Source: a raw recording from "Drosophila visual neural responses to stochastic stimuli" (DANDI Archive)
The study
The authors imaged neurons in the optic lobe of living Drosophila by two-photon microscopy during visual stimulation. They altered ion channel expression in single cell types to ask how the timing of excitatory and inhibitory inputs relates to the speed tuning of motion detection. Tm3 is one of the excitatory medulla inputs to T4, the direction-selective cell for light edges.

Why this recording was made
It is one of a set of Tm3 axon recordings from control flies and flies with channel knockdown. This female carries RNAi against the calcium channel cacophony in Tm3. The single panel shows GCaMP6f fluorescence, which brightens as calcium rises, in Tm3 axons (930 nm excitation). The clip is an excerpt, raw frames 10137-10916 of 11577, with 4 averaged per frame: 195 frames about 0.31 s apart, 0 to 59.69 s, assuming the stated 13 Hz (the series header says 3 Hz, taken to be an error). Averaging hides faster changes. Stimulus content and times, and scale, are not recorded. Stripes or uniform flicker are probably stray stimulus light. Stored frames appear already motion-corrected, so black margins and jumps can occur; one raw frame was also moved back. Contrast is fixed within the clip but set separately for each movie; orientation may be rotated or mirrored. The clip was not chosen for its content and may be uneventful.

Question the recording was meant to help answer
What are the calcium responses of Tm3 axons to visual stimuli when cacophony is knocked down, and how do they compare with those of control flies?

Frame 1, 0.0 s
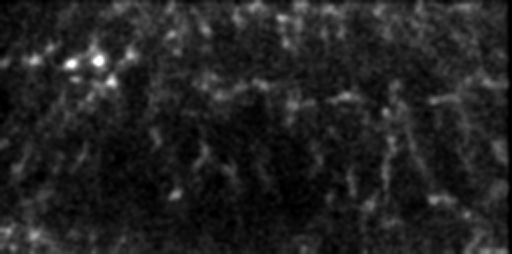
Tm3 neurons carry brightness increments into the fly's ON motion pathway, each pooling L1 input from several neighbouring columns (PMC4496578). In other work, light hyperpolarises L1 (PMC6845231). L1 then releases less glutamate, which inhibits its targets, so Tm3 depolarises, with GABAergic inhibition also helping to shape ON responses (PMC6845231). Its axon crosses the medulla, probably releases acetylcholine onto T4 dendrites in layer M10 (PMC5435463), and continues to the lobula. Depolarisation opens voltage-gated calcium channels in the boutons, notably cacophony, the Cav2 channel that triggers transmitter release (PMC11828482). Here RNAi should reduce cacophony in Tm3, and GCaMP6f asks how much calcium still enters and how quickly it rises and decays. T4 compares inputs with different timing, so slower or weaker Tm3 signals could shift the speeds it prefers.

In this frame, calcium is uneven across the arbors. A few neighbouring varicosities are far brighter than the rest, while a broken row of swellings, probably boutons or arbors in one neuropil layer, and the thin processes running from it are dimmer. The bright group may be responding to light in its columns, or may simply have higher resting calcium or more indicator; one frame cannot tell. Nor can it tell whether the dimmer majority is at rest, and its dimness does not demonstrate knockdown.

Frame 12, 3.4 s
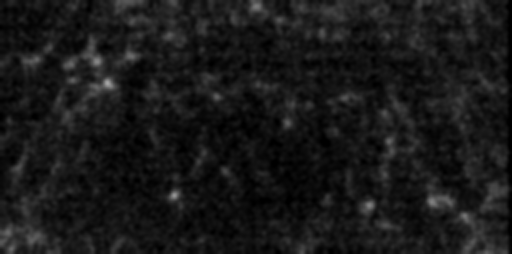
Calcium in the Tm3 terminals falls, recovers and falls again, so these axons are probably being driven rather than resting. The brightest varicosities dim by 1.2 s, are bright again at 1.8 and 2.2 s, then fade through 2.8 to 3.4 s with only a small rebound at 3.1 s. The row of swellings in the neighbouring layer follows the first pulse and rebounds more clearly at 3.1 s with the shafts, so the dim majority in my first note was probably not at rest. At 3.1 s the lower varicosity brightens strongly and briefly outshines the usually brighter pair, so nearby terminals need not receive equal drive.

Such shared timing across columns would fit a widespread light change that alternately depolarises and releases Tm3, with pumps and buffers clearing calcium between. Added stray light would not selectively brighten boutons, but a focus shift could contribute, especially at 3.4 s, when the row loses detail while a few swellings deeper along the shafts hardly dim. The two brightest varicosities lose more signal overall than a close neighbour, so part of their earlier brightness was probably transient calcium. If so, calcium entry persists despite the knockdown, perhaps through residual cacophony or other channels.

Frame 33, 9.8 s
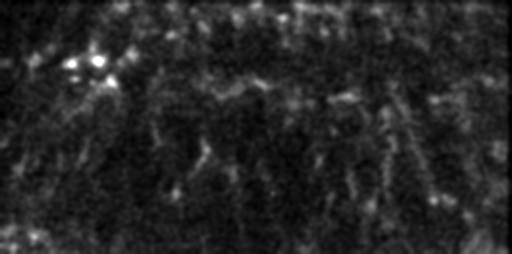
Tm3 terminals go through a quiet spell and then take up calcium together, the strongest rise so far. The bright varicosities and the neighbouring row fade until they are barely visible at 5.5 to 7.7 s, as expected if input weakens and pumps clear calcium. By 8.6 s two varicosities and the row have recovered part of the way, and by 9.8 s they, their neighbours and many thin axon shafts are bright. Spread across columns and layers, this probably reflects a shared light increment relieving L1 inhibition, though the stimulus is unknown.

The lower varicosity and a bouton flanking the pair brighten strongly only after 8.6 s, reaching half their rise about 0.3 s after the pair, perhaps because their columns were driven later. Several deeper swellings gain only modestly, far less than the boutons, which argues against a uniform gain in light, but their changing outlines mean a focus shift could still contribute. If mostly calcium, the rise supports substantial entry despite cacophony RNAi; without controls, it cannot show whether entry is reduced or slowed.

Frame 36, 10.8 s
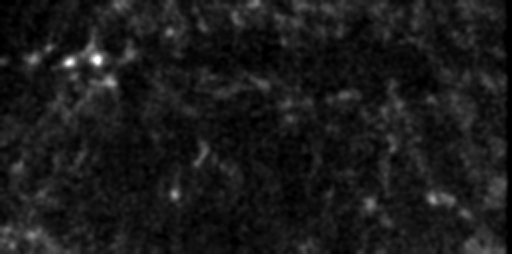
Tm3 terminals hold their raised calcium for about 0.7 s, then begin to lose it. Boutons, row and shafts stay lit with small dips to 10.5 s, then most dim together by 10.8 s. A drop within one 0.3 s step is plausible for GCaMP6f once depolarisation ends: voltage-gated channels close, and buffers and pumps lower calcium. Probably the shared ON drive has weakened, though a light decrement cannot be confirmed.

The fall is uneven. The lower varicosity, which brightened late, has already lost much of its signal, while the two brightest boutons remain strong, though display clipping could hide part of their decline. Its briefer response could reflect a column with different input timing, or smaller calcium entry. Several deeper swellings hardly change, again arguing against a uniform loss of light, but blurred shafts and small shape changes leave room for a focus shift. Sustained signal followed by quick decline gives no sign of grossly slowed clearance here; the knockdown's effect still needs controls.

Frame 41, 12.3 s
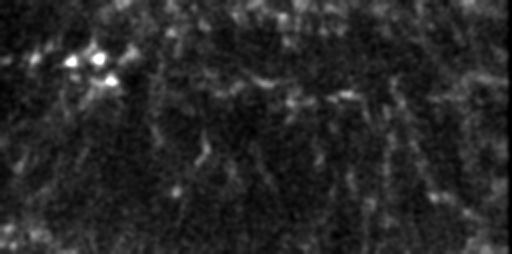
Tm3 terminals are taking up calcium again, which suggests that the ON drive returned after a brief lull. The two brightest boutons dim slightly further to 11.4 s, partly recover at 11.7 s and hold, then jump with their neighbours at 12.3 s. The neighbouring row and several shafts strengthen more modestly, while the deeper swellings hardly change, so this is not simply more light everywhere. Detail is softest at 11.4 s, so focus may exaggerate that dip.

The lower varicosity recovers in the same step as the pair at 11.7 s, slips back further than the pair at 12.0 s, then brightens abruptly at 12.3 s along with the process joined to it. Because it moves with the pair here but swings more widely, a fixed later input to its column is less likely, and calcium entry that needs stronger depolarisation fits better. A jump within one 0.3 s step shows no gross slowing of calcium entry here despite cacophony RNAi, though averaging hides the true onset and controls are still needed.

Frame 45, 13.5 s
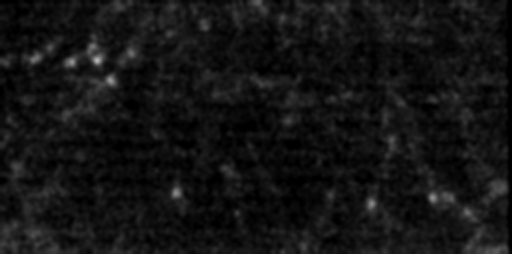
Tm3 terminals lose calcium twice in this interval, briefly at 12.6 s and much more deeply at 13.5 s, with a full recovery at 12.9 s between. The shared timing across columns and layers again suggests a common visual drive that lapses, returns and lapses, with pumps and buffers lowering calcium each time. The neighbouring row and shafts already weaken at 13.2 s, while the bright boutons stay high until the 13.5 s collapse, so calcium may persist longer in those boutons, although clipping could hide an earlier decline there.

The lower varicosity dips more than the bright pair at 12.6 s but recovers with it at 12.9 s. That weakens my idea of a fixed later input and better fits calcium entry that needs stronger depolarisation.

The deeper swellings stay visible and compact at 13.5 s, which argues against a general loss of light or focus, though a small depth shift remains possible. Fast rises and falls persist despite cacophony RNAi; controls must show whether they are reduced.

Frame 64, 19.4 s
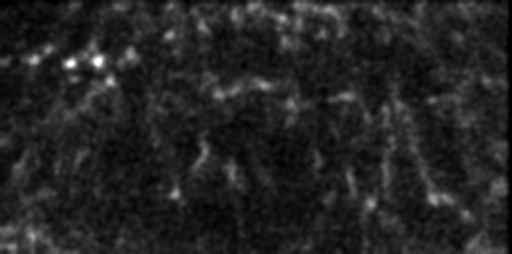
Tm3 terminals pass through a second quiet spell and then refill with calcium together. After the 13.5 s drop, the row and shafts are back at rest by 13.8 s, while the bright pair still holds about a fifth of its raised signal and takes until about 14.5 s to lose it. That tail of roughly a second lies well below display clipping, so calcium probably does outlast the drive in these boutons, through a larger load or slower clearance. All stay low to about 17.8 s. Boutons begin to recover from 18.2 s, reach a first small peak at 18.8 s and dip at 19.1 s; at 19.4 s the bright pair surges while the row, shafts and terminals in the layer beyond them light up. This resembles the rise at 8.6 to 9.8 s, about 10 s earlier, so a repeating stimulus is likely, though two rises cannot prove it.

The lower varicosity is already as bright as the pair at 18.5 s, then gains less, which weakens my idea that it needs stronger depolarisation. The deeper swellings persist through the quiet spell and gain far less in proportion than the boutons, suggesting a high baseline signal. Repeated strong calcium entry survives cacophony RNAi, but its normal size remains unknown.

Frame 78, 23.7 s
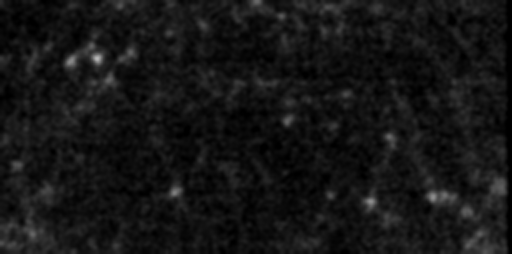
Tm3 terminals stay active for about 4 s, with calcium rising and falling, then lose most of it between 23.1 and 23.7 s. The bright pair dips at 20.0 s, peaks at 20.6 s, dips again at 21.5 s and recovers, so the ON drive is probably fluctuating within a longer active phase. This drop comes about 10 s after the 13.5 s collapse, itself about 10 s after the 3.4 s fade, which strengthens the case for a repeating stimulus.

The layers differ in how much calcium they keep between pulses. The row returns to its 19.4 s level at 20.6 and 22.5 s, yet falls almost to rest at 21.5 s, when the pair keeps about two thirds of its raised signal; at 23.4 s it again empties sooner. Calcium probably lingers in those boutons, or their columns may receive steadier drive. The lower varicosity is strongest at 20.6 s and then follows the pair with deeper dips, so its earlier lag was not a fixed property.

Deeper swellings remain distinct at 23.7 s, so lost light or focus alone is unlikely. Repeated refilling continues despite cacophony RNAi.

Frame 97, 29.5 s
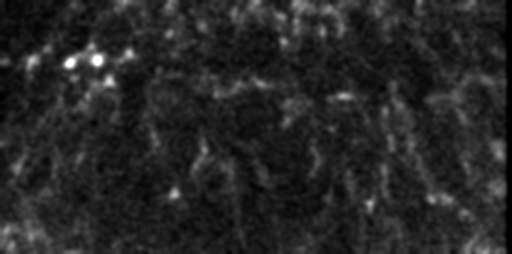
Tm3 terminals clear their remaining calcium, rest for about 4 s, and then refill together for a third time. The bright pair is down to its low level by about 24.3 s, stays there until 28.3 s, jumps at 28.6 s, hesitates at 28.9 s and is stronger still at 29.5 s. The row, the shafts and the terminals beyond them rise alongside. The strong rises at 9.8, 19.4 and 29.5 s are now about 10 s apart, so a repeating stimulus is very likely, with the ON drive lapsing and returning each cycle.

At 28.6 s the lower varicosity is still diffuse and modest while the pair is already bright, and the bouton flanking the pair is as modest; both nearly catch up by 29.5 s. The lower varicosity lagged in the first cycle but not the second, so its timing varies, perhaps through a small focus shift.

The deeper swellings brighten too, but by far less in proportion than the boutons, so a general gain in light is unlikely; they may also admit a little calcium. Calcium entry repeats without obvious run-down despite cacophony RNAi, through residual cacophony or other channels; its normal size remains unknown.

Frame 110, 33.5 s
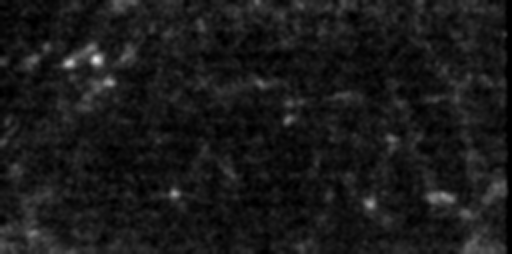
Tm3 terminals go through a third active phase of about 4 s, then lose much of their calcium within one step, between 33.2 and 33.5 s. This drop follows those at 13.5 and 23.7 s by about 10 s each, so the end of the drive now repeats as well as its onset, strongly supporting a cyclic stimulus. Within the phase, calcium dips at 30.2 s, surges across boutons, row, shafts and the terminals beyond them at 30.8 s, then pulses again at 32.0 and 33.2 s with clear dips between. Probably the ON drive fluctuates about every 1.2 s, or faster than this sampling resolves, with pumps and buffers lowering calcium between pulses.

The bright pair recovers almost fully at each pulse but peaks no higher, so calcium does not build up in those boutons over the phase, although they still keep more between pulses than the row does. The lower varicosity follows the same pulses and is stronger at 32.0 and 33.2 s than at 30.8 s.

At 33.5 s the deeper swellings persist, but one broadens and another stands out more, so a small depth shift may exaggerate the fall. Calcium entry still follows each cycle despite cacophony RNAi.

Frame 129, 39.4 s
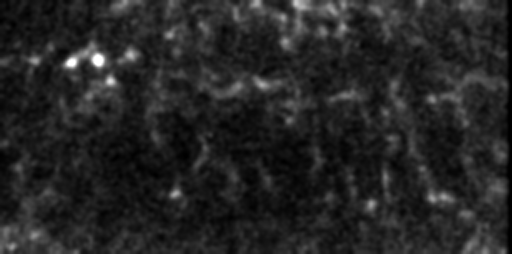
Tm3 terminals empty quickly, rest, and then refill for a fourth time. The bright pair loses most of its remaining calcium between 33.5 and 33.8 s, is near rest by 34.5 s and stays low to about 38.2 s. It recovers modestly at 38.5 s, strongly at 38.8 s, and surges at 39.4 s with the row, the shafts and the terminals beyond them. This rise comes about 10 s after the one at 29.5 s, so the ON drive is very probably cyclic. The short tail after collapse resembles the one after 13.5 s, so it seems to be a regular feature of these boutons.

The lower varicosity is still diffuse at 38.5 s and compact and bright at 39.4 s, as in the third cycle. It has now lagged the pair in three of four rises, so I dismissed a local difference too readily. The bouton flanking the pair lags by the same half second or so, while the row keeps pace with the pair. Later input, a higher threshold for calcium entry, or smaller early entry could explain this, and a focus shift at one terminal is a less complete answer.

Deeper swellings stay visible during the rest and gain modestly. Calcium entry shows no obvious run-down despite cacophony RNAi, but controls must show its normal size.

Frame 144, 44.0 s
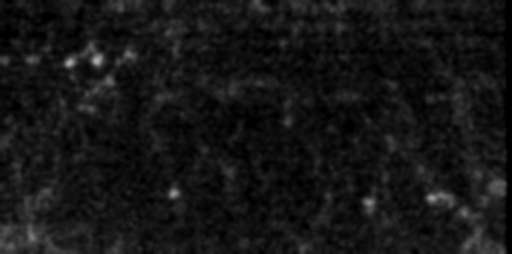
Tm3 terminals go through a fourth active phase of about 4 s, then lose most of their calcium together between 43.4 and 44.0 s, again about 10 s after the previous collapse. Within the phase, calcium dips at 40.0 s, builds to a strong surge across boutons, row, shafts and the terminals beyond them at 41.8 s, and falls by 42.5 s. The ON drive is probably pulsing, with clearance between pulses.

At 43.1 s the bright pair and lower varicosity rebound strongly, while the row stays at its dip level; by 43.4 s the row and shafts have partly recovered, with one shaft near full strength. So the last pulse reaches all layers but is weaker in the row. This revives the idea that the bright boutons receive stronger late drive or keep calcium better; the strong row pulse just before the third collapse shows it is not invariable. The lower varicosity follows the pair's later dip and rebound, so its lag appears mainly at onset.

Deeper swellings stay distinct at 44.0 s, arguing against lost focus alone. Entry and fast clearance persist despite cacophony RNAi.

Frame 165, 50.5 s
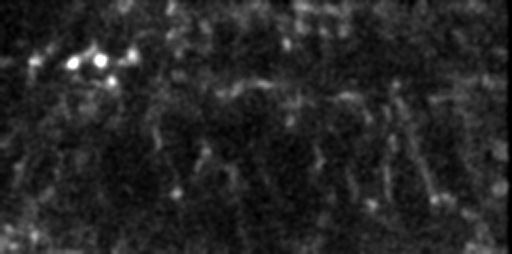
Tm3 terminals clear their calcium, rest for about 4 s, and refill for a fifth time. The bright pair is low by 44.9 s and creeps up only slightly before 48.3 s. A first step at 48.6 to 48.9 s lights boutons, row and shafts part of the way, calcium dips again at 49.2 s, and by 50.5 s boutons, row, shafts and the terminals beyond them are strongly lit. This keeps the roughly 10 s spacing of earlier rises and probably marks the returning ON drive. A partial step before the surge also appeared near 8.6, 18.8, 28.6 and 38.5 s, so calcium entry may build in two stages, perhaps because the stimulus does.

The lower varicosity again trails the pair, as does the bouton flanking it, but the lower one changes from a faint oblique process to a compact bouton as the whole arbor shifts slightly. Tissue movement could therefore be bringing it into focus, which weakens its lag as evidence of different input.

The deeper swellings gain modestly, far less in proportion than the pair, so added light alone cannot explain the surge. Calcium entry still shows no obvious run-down despite cacophony RNAi.

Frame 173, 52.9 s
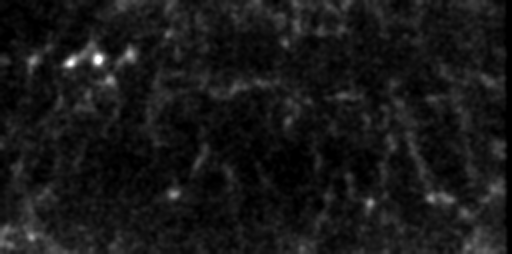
Tm3 terminals sustain their fifth calcium response for about 2 s and then begin to lose it, most clearly between 52.6 and 52.9 s. The bright pair changes little until that last step, whereas the row and shafts dip at 50.8 s, recover by 51.4 s and weaken again by 52.6 s. The ON drive is probably fluctuating again, with calcium lasting longer in the pair, although clipping could hide smaller dips there. The previous collapses, about 10 s apart, put the next near 54 s, so this fall could be its start or another dip within the active phase.

The lower varicosity starts declining by 51.4 s, well before the pair, so my view that it differs mainly at onset was too narrow. It may receive weaker drive or admit less calcium, but its blurred outline at 51.7 s keeps a focus shift possible. Deeper swellings persist at 52.9 s, arguing against lost light alone. Sustained calcium despite cacophony RNAi still needs comparison with controls.

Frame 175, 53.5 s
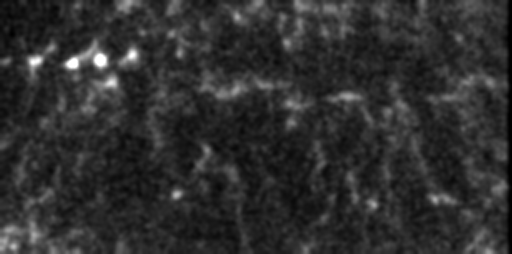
Tm3 terminals refill with calcium together, so the fall at 52.9 s was a dip within the fifth active phase rather than the start of its final decline. Calcium hardly changes in the boutons at 53.2 s, then jumps by 53.5 s in the bright pair, their flanking boutons, the row and the terminals beyond it. A renewed pulse of ON drive probably reopened voltage-gated calcium channels across these columns.

The lower varicosity rises in the same step as the pair, so any lag is not evident for this pulse. The row joins this late rebound more fully than in the fourth cycle, which weakens the idea that late drive favours the bright boutons.

The dark background lifts to its highest level of the clip so far, and the deeper swellings brighten on average by about the same small amount, so stray stimulus light has probably been added everywhere. The boutons gain about five times as much and the row more than twice as much, so most of their rise is calcium. If the display did brighten, that increment may itself be what drove Tm3. Rapid entry persists despite cacophony RNAi.

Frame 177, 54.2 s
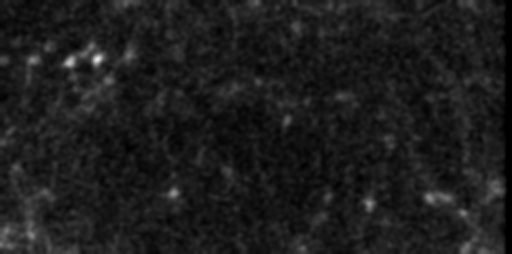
Tm3 terminals lose their calcium together after the last pulse, and this looks like the end of the fifth active phase. It comes about 10 s after the 44.0 s collapse, as the cycle predicted, although the clip must continue to show that the signal stays low. A pulse also came just before each earlier collapse, near 12.9, 23.1, 33.2 and 43.4 s, but pulses recur throughout each phase, so the last one need not be special.

The row and shafts have lost more than half their signal by 53.8 s, and the flanking boutons and lower varicosity dim in both steps. The bright pair dims less at 53.8 s and falls steeply by 54.2 s, when it still keeps about a third of its raised signal and the row almost none. Calcium probably outlasts the drive in the pair, because this difference lies below clipping.

The deeper swellings persist, and the background eases only slightly from its 53.5 s peak, staying well above its level in earlier rests, so lost focus or light is not the cause. If the display remains bright, Tm3 is giving a transient response to a sustained increment. Clearance within about 0.6 s shows no gross slowing despite cacophony RNAi.

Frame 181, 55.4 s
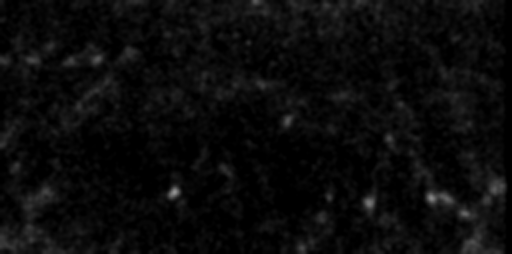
Tm3 terminals stay low after the last pulse, so the fall at 54.2 s was the end of the fifth active phase, as the 10 s cycle predicted. The bright pair loses most of its remaining excess signal by 54.5 s and reaches its resting level by about 54.8 s, while the row and shafts remain dim. Voltage-gated channels have probably closed as ON drive lapsed, leaving pumps and buffers to lower the last calcium.

The background stays raised and even until 55.1 s, then drops at 55.4 s to the lowest level of the clip, while the deeper swellings stay visible. That step is probably stray stimulus light going out, and it accounts for the small dimming of the boutons at that moment. Its separate timing makes the earlier bouton decline more convincing as calcium. No calcium rise accompanies the step, as expected if an ON cell sees light removed.

The lower varicosity alternates between a spot and an oblique process even as calcium falls, so small tissue shifts change what is in focus there, and I would give its apparent lags less weight. Clearance again shows no gross slowing despite cacophony RNAi.

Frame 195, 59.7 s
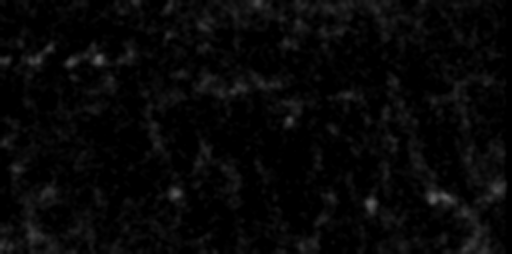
Tm3 terminals rest, with calcium low and no sixth response by the end of the clip. The bright pair varies only within frame-to-frame flicker, and the row and shafts stay faint. Earlier partial rises appeared about 5 s after each collapse, so one was due near 59 s. Its absence probably means that the drive has stopped: the stray stimulus light and its faint striping, present in every earlier rest, have been gone since 55.4 s. The earlier rests were therefore probably not darkness, whereas this one may be. The pair's resting signal above its surroundings is about the same in both.

The oblique process by the lower varicosity fades while a nearby shaft becomes easier to see, probably because the tissue drifted slightly in depth. Deeper swellings dim by roughly a tenth to a third. Most of them also slipped slowly during earlier rests and recovered with the next phase, so I treated them too readily as a steady reference: they may carry a small, slowly decaying calcium signal, or move slightly in focus.

Across the clip, Tm3 shows five complete rounds of strong calcium entry and fast clearance despite cacophony RNAi, through residual cacophony or other channels. Without controls and stimulus times, the knockdown's effect on response size or speed remains unknown.

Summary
Tm3 axons carry brightness increments to T4. In other work, light relieves L1's glutamatergic inhibition (PMC6845231), Tm3 depolarises, and voltage-gated channels admit calcium for transmitter release. Here GCaMP6f shows Tm3 terminals filling and emptying together about every 10 s. The clip opens during a response that fades by 3.4 s. Five active phases follow, with strong surges by 9.8, 19.4, 29.5, 39.4 and 50.5 s and collapses near 13.5, 23.7, 33.5, 44.0 and 54.2 s. Calcium also pulses within each phase, most regularly in the third, at about 1.2 s intervals. Boutons, the neighbouring row of swellings and axon shafts take part, which probably reflects shared, cyclic visual drive; similar rises about 10 s apart occur in one control and two other knockdown flies of the set. Deeper swellings rise only modestly, so stray light or focus alone cannot explain the responses, although both probably contribute. The terminals rest from about 54.8 s. Stray stimulus light goes out at 55.4 s, so the missing sixth response probably means the stimulus stopped.

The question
This movie answers the question partly. It describes responses under cacophony RNAi: repeated, widespread calcium rises with fast onset and clearance, and no run-down over five cycles; the bright pair even gains about a fifth. The bouton jump at 12.3 s, the pulses at 30.8, 32.0 and 33.2 s and the collapse by 33.5 s show this best. Calcium entry therefore persists, through residual cacophony or other channels; knockdown efficiency is unknown. The movie cannot say whether responses are smaller, slower or differently tuned than in control flies, because stimulus times are missing, averaging hides fast kinetics, and clipping may flatten the brightest boutons. In one control clip the most responsive areas rose by about 2.3 times their rest level, against 2.3 to 3.8 times in three knockdown flies, but with different planes and unknown stimuli this is no test.

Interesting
1. The bright boutons hold calcium longer than the row, between pulses (21.5 s) and after collapses (13.8 and 54.2 s). The tails lie below clipping, so I am fairly confident of the difference but not its cause: terminals may differ in calcium load, clearance or column input. Unclipped, faster imaging of identified single Tm3 axons with local flashes would test it.

2. Calcium recovers partly before each strong surge (8.6, 18.8, 28.6, 38.5 and 48.9 s), sometimes dipping again first, and the lower and flanking boutons often trail the pair. The early step is fairly certain, but its origin is not; the stimulus may simply have this structure, or the circuit may shape it. Aligning responses to the stimulus record and recording L1 as well would separate these.

3. Deeper swellings stay visible through rests, gain modestly in active phases, and most sink slowly over each rest. They may have high resting calcium with slow clearance, more indicator or autofluorescence, or move slightly in focus. My confidence in any one is low. A calcium-independent second fluorophore and imaging through depth would help, also checking for drift.

